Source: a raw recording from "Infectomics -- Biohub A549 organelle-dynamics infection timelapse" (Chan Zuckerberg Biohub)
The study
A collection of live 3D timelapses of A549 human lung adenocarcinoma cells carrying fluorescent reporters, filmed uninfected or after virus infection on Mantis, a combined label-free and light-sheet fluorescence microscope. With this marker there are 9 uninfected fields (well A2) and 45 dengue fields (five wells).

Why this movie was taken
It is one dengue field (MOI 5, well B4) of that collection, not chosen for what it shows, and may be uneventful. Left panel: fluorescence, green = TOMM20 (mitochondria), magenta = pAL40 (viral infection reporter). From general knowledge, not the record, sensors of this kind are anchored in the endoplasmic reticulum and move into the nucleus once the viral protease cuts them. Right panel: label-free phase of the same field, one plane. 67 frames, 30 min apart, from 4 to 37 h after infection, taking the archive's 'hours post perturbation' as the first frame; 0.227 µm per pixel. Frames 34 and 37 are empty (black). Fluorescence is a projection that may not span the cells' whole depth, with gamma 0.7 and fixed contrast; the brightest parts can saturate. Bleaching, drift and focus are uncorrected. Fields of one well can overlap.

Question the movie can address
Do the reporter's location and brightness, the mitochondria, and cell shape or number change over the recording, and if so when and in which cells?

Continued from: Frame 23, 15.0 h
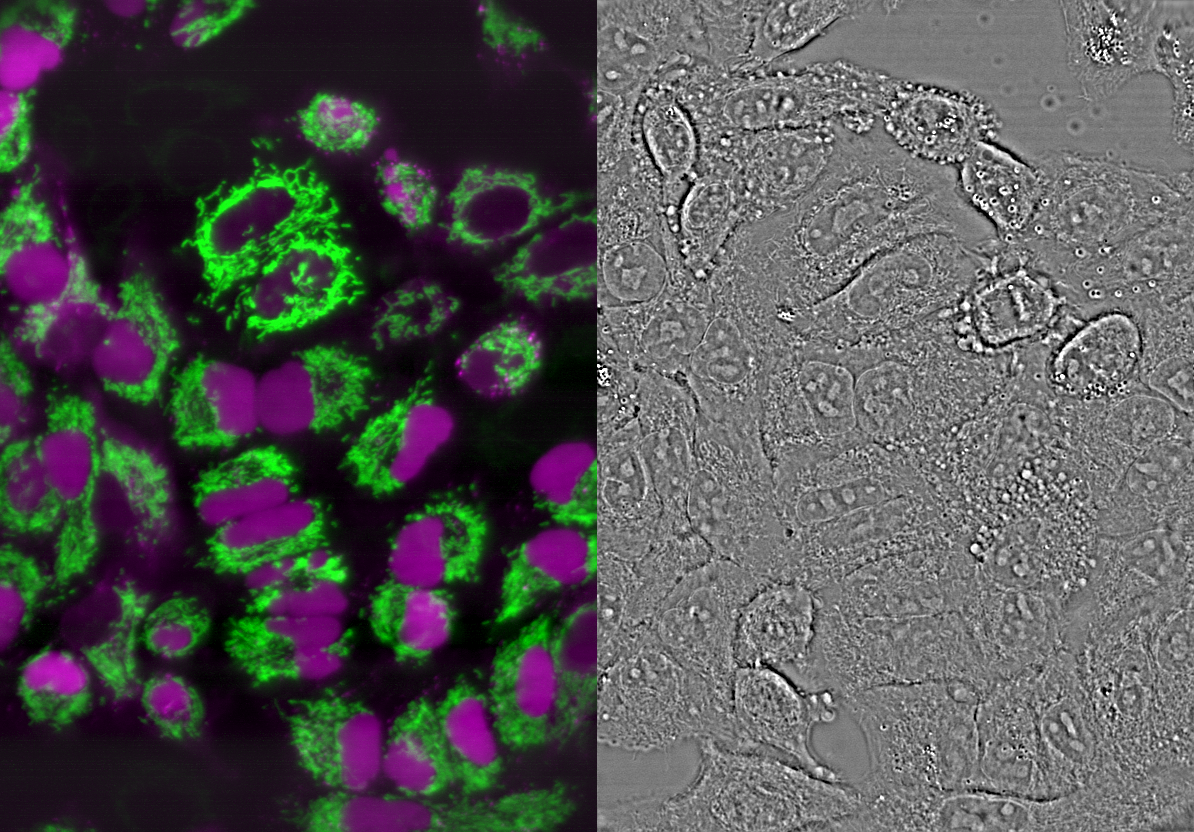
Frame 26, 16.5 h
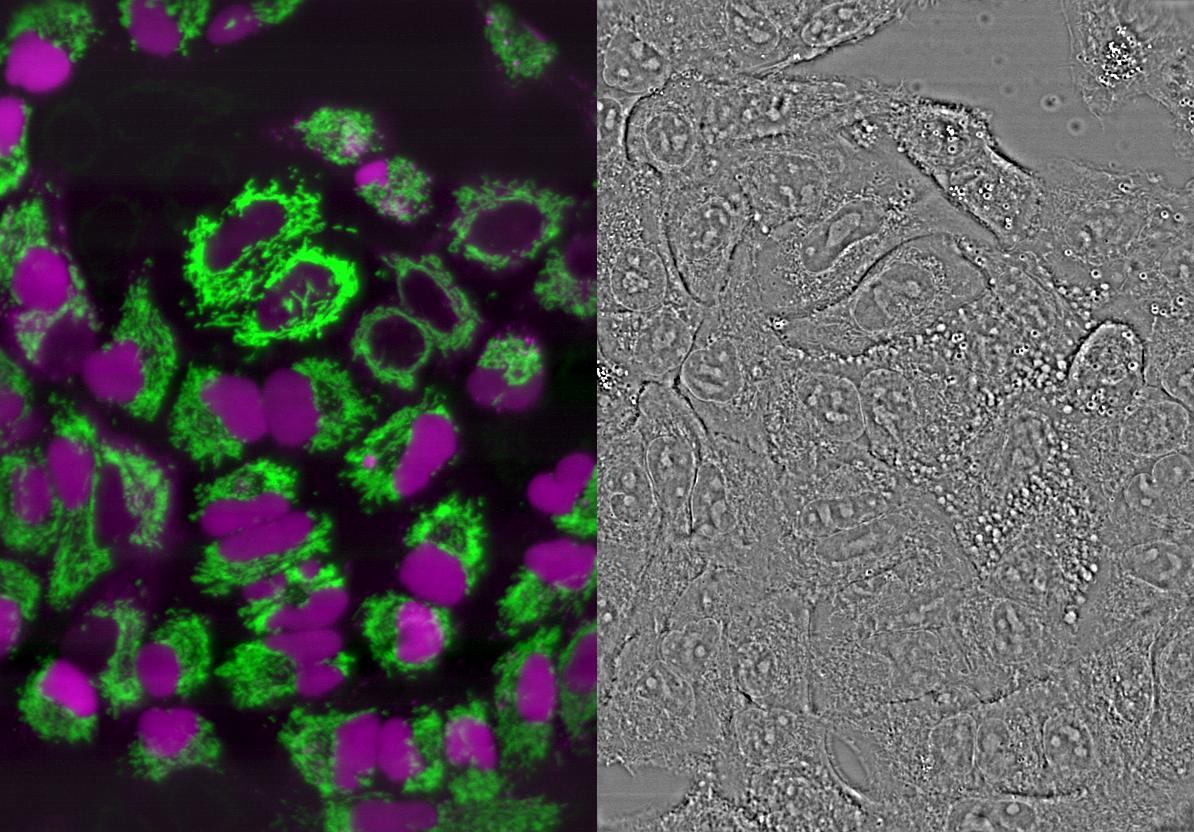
The remaining ring-shaped cell completes mitosis and gives a second negative test of nuclear loading. By 15.5 h it has two daughters, and through 16.5 h TOMM20-labelled threads ring nuclei that stay dark. The lower-left daughters instead keep reporter-filled nuclei, which enlarge as the cells flatten and their mitochondria shift to one side. A releasable, perhaps protease-cleaved, pool must therefore exist first.

The left-side sisters born at 4.5 h make the same point more sharply. One now holds about four times as much reporter in its nucleus as the other, which keeps bright reporter in its cytoplasm around a dim nucleus. Sisters began with similar contents, and the second is plainly not short of reporter, so a dim nucleus can mean uncleaved sensor. Infection taking hold in only one of them is a good explanation, but the virus itself is not seen.

The persistently rounded cell now looks less like a dying cell than I suggested. Its peripheral reporter puncta give way to diffuse signal in a probable nucleus beside compact mitochondria, suggesting pool release, though cell reorientation could contribute.

In the upper pair, reporter is now a small spot in one cell and diffuse in the other, so calling both regions nuclear was premature. Mitochondria stay threadlike elsewhere, with no widespread damage.

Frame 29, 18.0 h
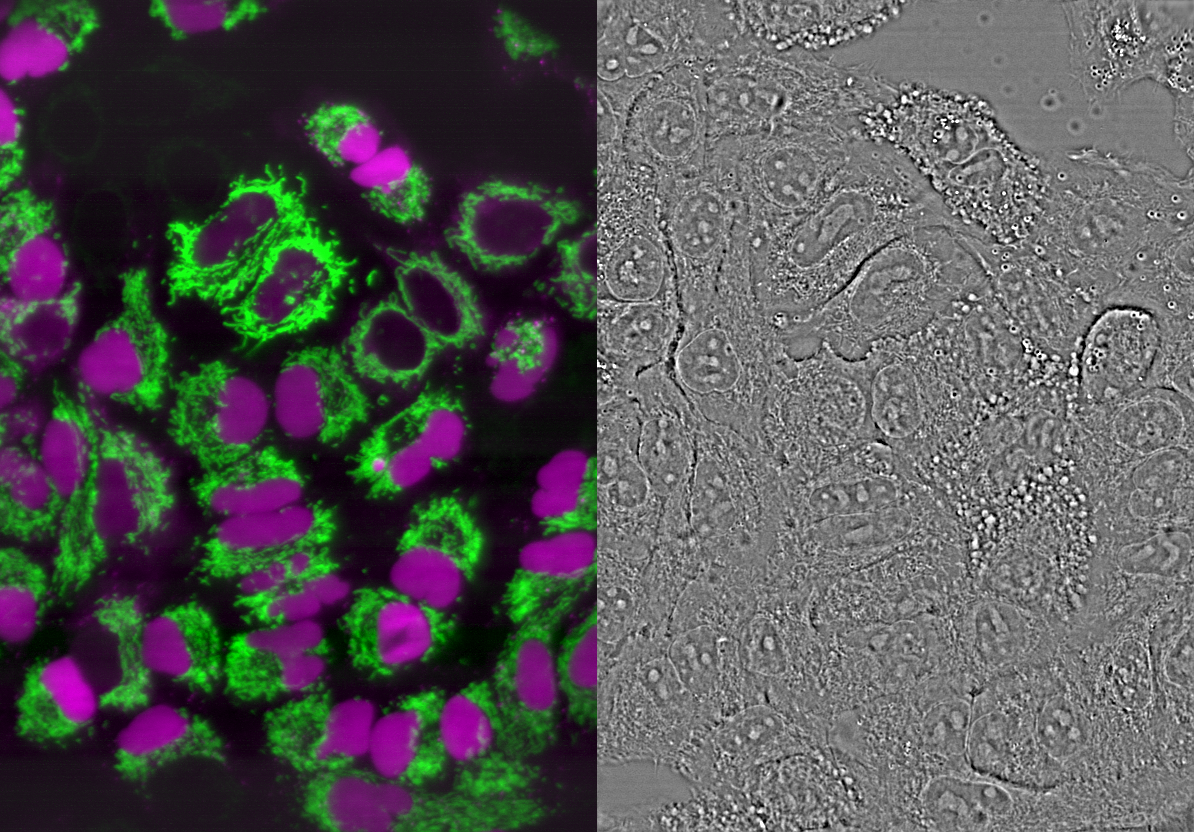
Reporter is held in nuclei by an intact envelope, and the lobed nucleus in the lower-central stack now leaks for the second time. It loses at least 60% of its nuclear reporter at 17.5 h, when a faint haze fills its surroundings, then regains it in the same lobes by 18 h, just as it did around 13.5 h. The cell never rounds and its TOMM20-labelled mitochondria stay largely networked, so repeated nuclear-envelope rupture with resealing and re-import fits better than mitosis. In other cells, ESCRT-III repairs interphase ruptures (PMC5069351). A misshapen nucleus with satellite lobes, left from its last division, probably has a weak envelope. The leak confirms a soluble nuclear pool but does not show what released it.

In the upper pair, both cells now carry bright reporter in nucleus-sized regions, and phase shows them flattened with nucleoli. My 16.5 h retraction was therefore too cautious: reporter is now nuclear in both, well after division. One dim left-side nucleus also brightens modestly, consistent with asynchronous protease cleavage. The ring-shaped daughters stay dark, and no labelled cell clearly divides.

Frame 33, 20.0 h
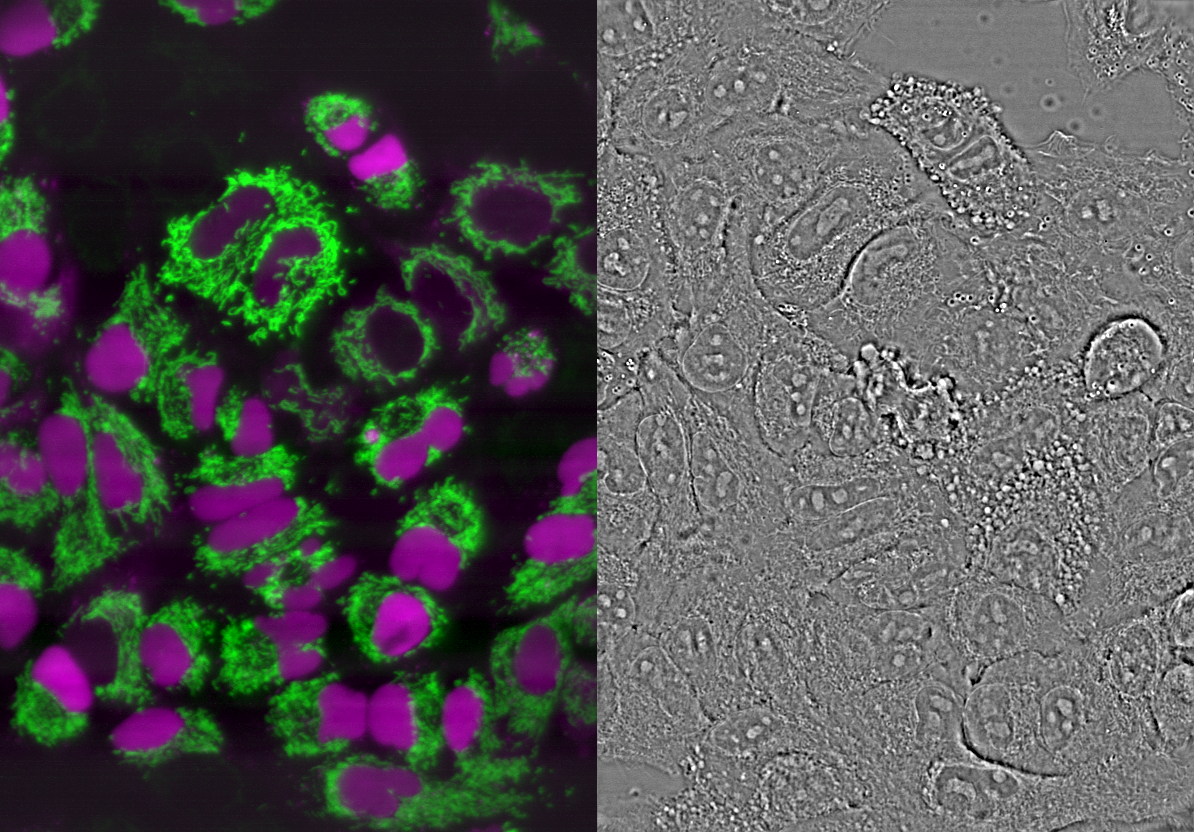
Two adjacent central cells with reporter-filled nuclei enter mitosis an hour apart. The left cell is fully rounded at 18.5 h, with its reporter dispersed and its TOMM20 network in short pieces. By 19 h its two daughters have compact, refilled nuclei, again consistent with re-import within about 30 min, and by 20 h they have flattened.

The right cell keeps a filled nucleus through 19 h. At 19.5 h it has drawn in on retraction fibres, its nuclear outline is gone and its reporter is spread thinly through the cell, which fits envelope breakdown at mitosis. At 20 h it is narrowed at the middle and covered in blebs, with mitochondria threading through the waist. Blebbing cytokinesis is the most likely reading. Death is the alternative, because the cell looks shrunken and its markers are dim, although a rounded cell can also rise out of the imaged depth. Refilled daughter nuclei would decide between them.

The ring-shaped daughters stay dark, and most other cells keep networked mitochondria, so no damage beyond this one ambiguous cell is evident.

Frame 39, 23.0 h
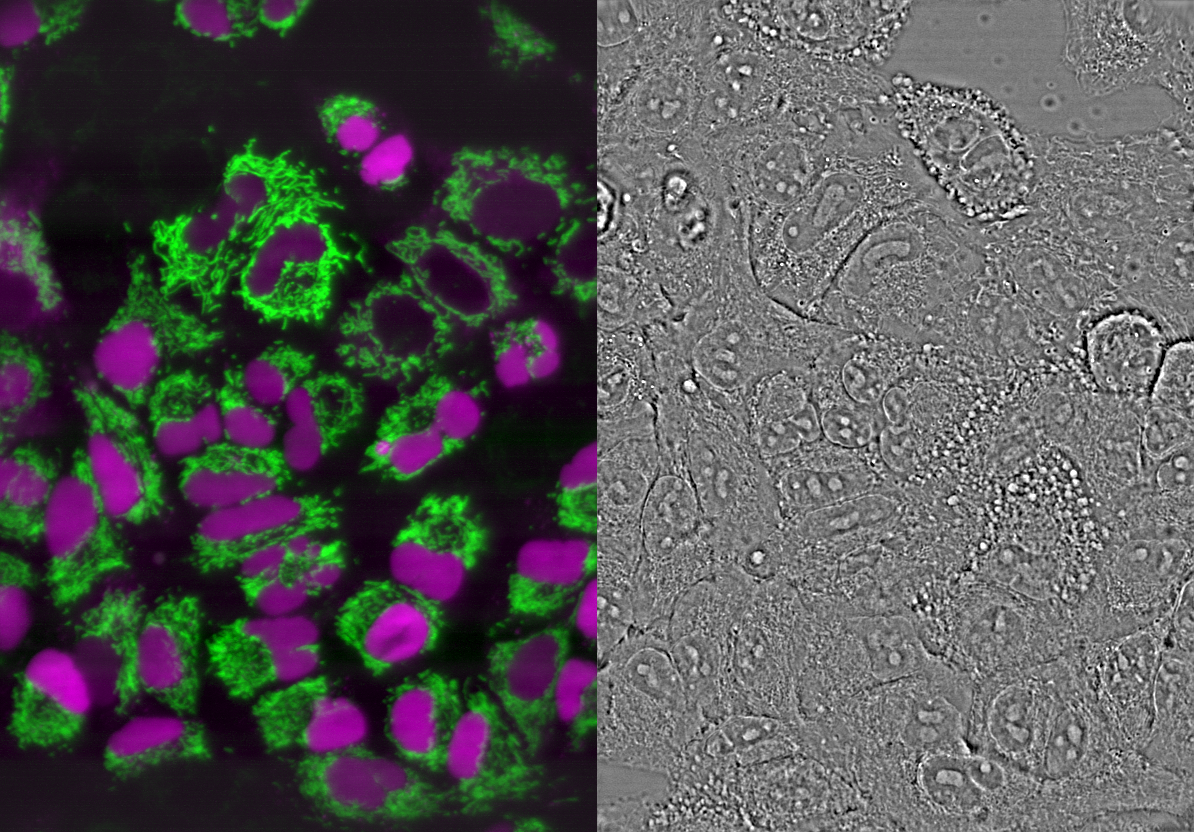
The blebbed central cell completes its division. Where it stood, two flat cells with reporter-filled nuclei and TOMM20-labelled mitochondria are present by 21 h and persist to 23 h, although one nucleus is constricted into two lobes, a sign of an untidy mitosis. A right-edge cell also disperses its nuclear reporter at 20 h and is two bright-nucleus daughters by 21 h.

The first likely death is at the left edge. The reporter-filled sister from the 4.5 h division, still intact at 20 h, is replaced by 21 h by refractile, vesicle-like material with scraps of TOMM20; the material breaks into separate bodies by 23 h, with no daughters forming. The other sister, with cytoplasmic reporter around a dim nucleus, survives and spreads into the space beside the debris. The pair thus differ in fate as well as reporter state, suggestive for a viral cause but only one case.

Elsewhere, nuclear reporter is largely stable, the ring-shaped daughters stay dark, and mitochondria remain threadlike. The persistently rounded cell stays round, its reporter now wrapping around mitochondria. Widespread viral damage is still not visible.

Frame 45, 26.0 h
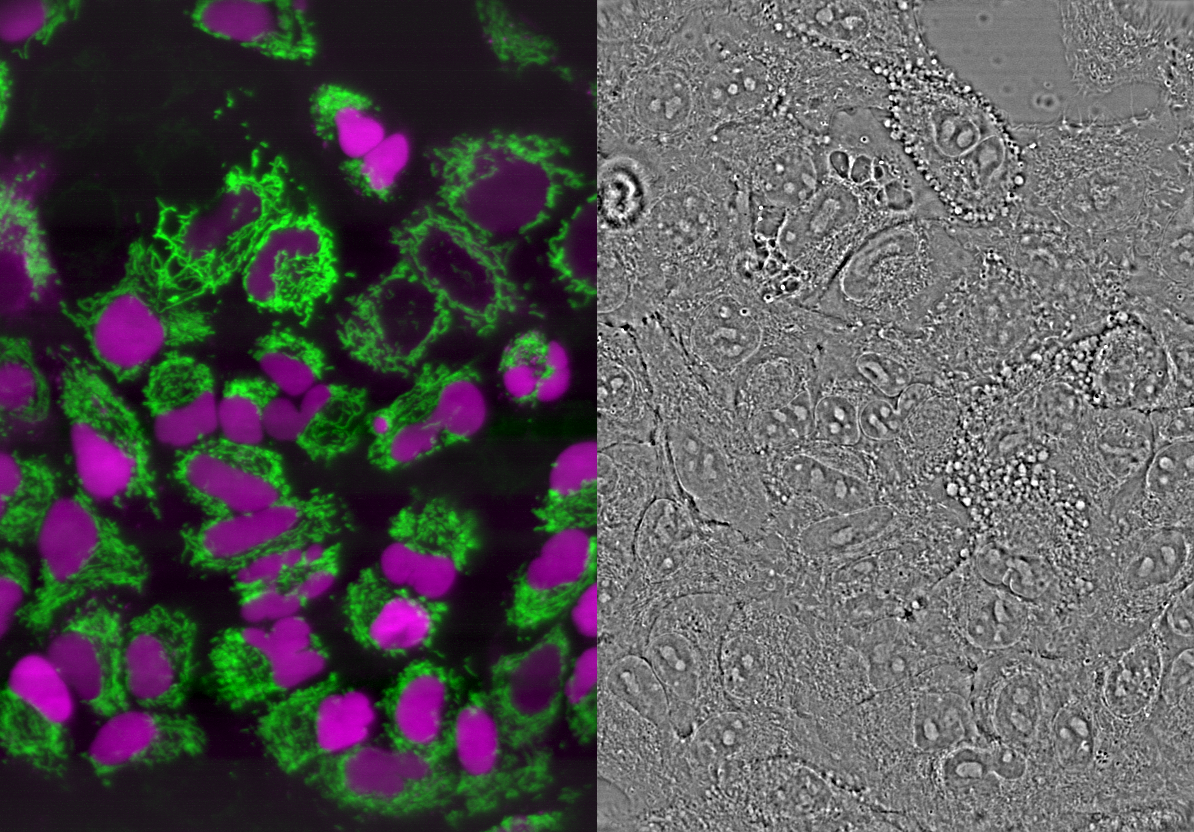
One highly TOMM20-labelled cell in the upper-central pair becomes vacuolated, the first clear stress-like change in a flat cell that stays attached. Vesicles appear at both ends of it by 24 h and enlarge into clear vacuoles by 24.5 h, persisting to 26 h. Its mitochondria thin into longer strands and loops, probably pushed aside by the vacuoles, while its nucleus stays intact with only modest reporter. Swollen ER, endosomes or macropinosomes could produce this; TOMM20 overexpression is as plausible a cause as dengue, and the neighbouring cell shows no comparable vacuoles.

Nuclear reporter now changes in both directions without mitosis. At lower left, a dim nucleus brightens gradually. One upper-right ring-shaped daughter, dark since birth, begins to fill, while the central ring-shaped daughters stay dark. At lower right, a nucleus that was filled at 18.5 h has faded steadily to about a third by now, while adjacent nuclei keep theirs. Loss of the soluble pool by turnover or export, without fresh cleavage, could explain this better than bleaching, which would dim the neighbours too.

The persistently rounded cell loses its refractile rim by 26 h, with reporter still filling a lobed, probably nuclear region, which argues against dying. No labelled cell clearly divides.

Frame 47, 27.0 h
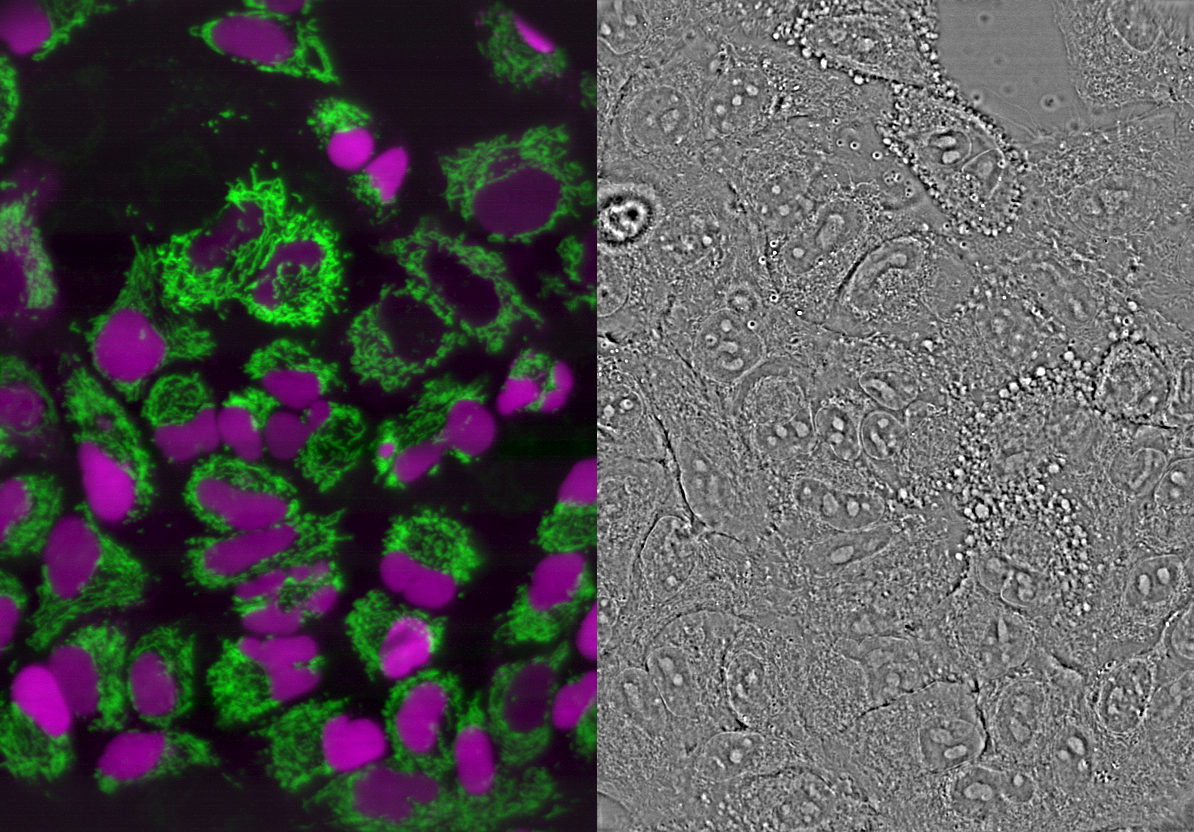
The highly TOMM20-labelled cell in the upper-central pair recovers from its vacuolation, so that change was a reversible stress rather than the start of death. Its clear vacuoles shrink to a few by 26.5 h and are gone by 27 h. The mitochondrial strands and loops they had probably pushed aside fill back in around an intact nucleus. Loss within an hour fits macropinosomes or swollen endosomes that fuse, shrink or empty better than progressive ER swelling, though the vacuoles' identity is not shown, and neither dengue nor TOMM20 overexpression can be assigned as the cause.

The persistently rounded cell regains its refractile rim at 26.5 h and loses it again by 27 h. Its reporter lobes change shape around the mitochondria, suggesting fluctuating contraction and attachment rather than stable spreading.

The central ring-shaped daughters' nuclei stay dark, while their upper-right counterpart keeps its modest new nuclear signal. Most filled nuclei hold their reporter, except the fading one at lower right; mitochondria remain threadlike, and no labelled cell clearly divides.

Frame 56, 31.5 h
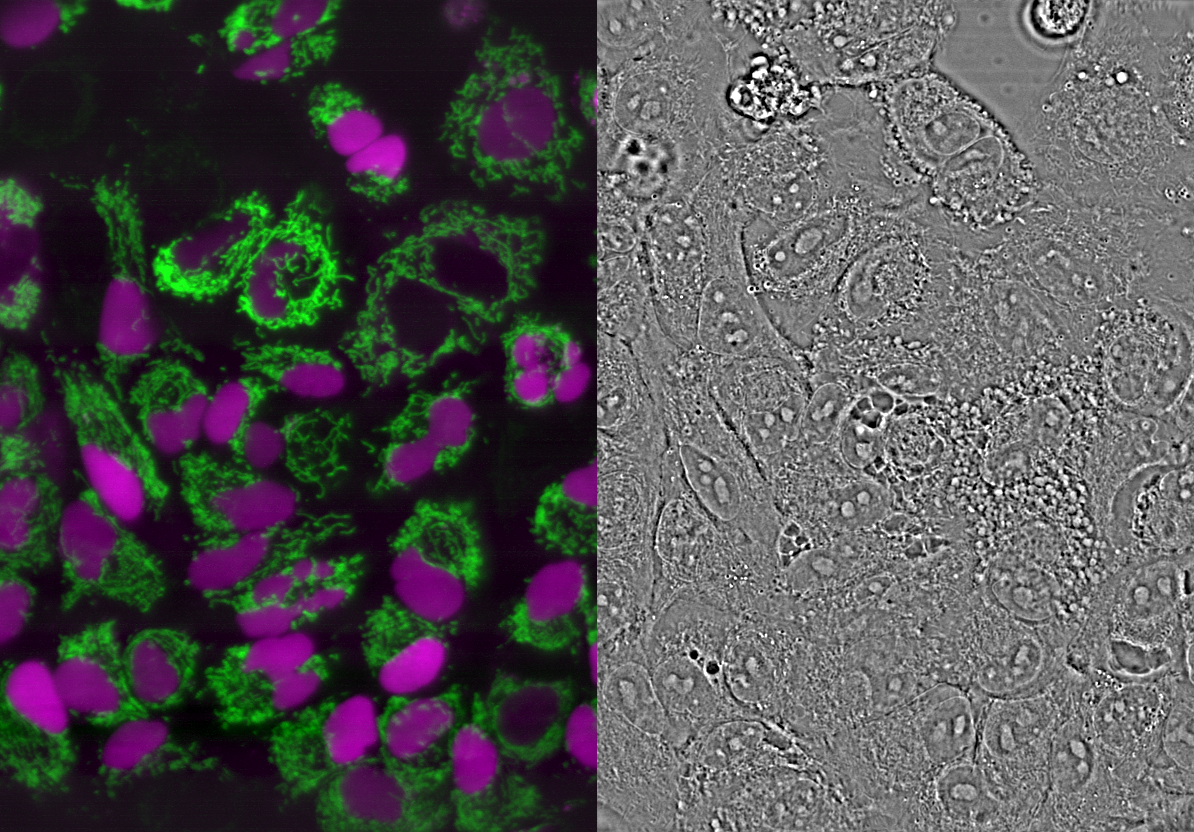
Local injury is becoming more frequent, while most of the sheet stays intact. A reporter-bright cell at the upper-right gap rounds and loses its TOMM20 signal by 27.5 h and blebs by 28.5 h; a small refractile body remains at 31.5 h with little reporter and no daughters. Death is the better reading, though detachment out of the imaged depth could also dim the markers.

Division is not over: the surviving left-edge sister, with cytoplasmic reporter around a dim nucleus, rounds and splits at 28.5 h, and its daughters' nuclei remain dim.

From 29.5 h a central cell and one at the right edge vacuolate. The central cell's nucleus becomes smaller and rounder, and its mitochondria thin into sparse loops. These cells carry ordinary TOMM20 levels, which weakens my overexpression explanation and makes a shared stress, possibly dengue, more plausible.

The long-rounded cell is flatter, and reporter fills several separate lobes around its mitochondria. That pattern suggests mitotic slippage or failed cytokinesis, but neither was seen directly.

The ring-shaped lineages now differ. The central daughters stay dark, while the upper-right one has about doubled its nuclear reporter since birth, without mitosis, so a cell can turn positive very late. The lower-right nucleus has faded to nearly dark.

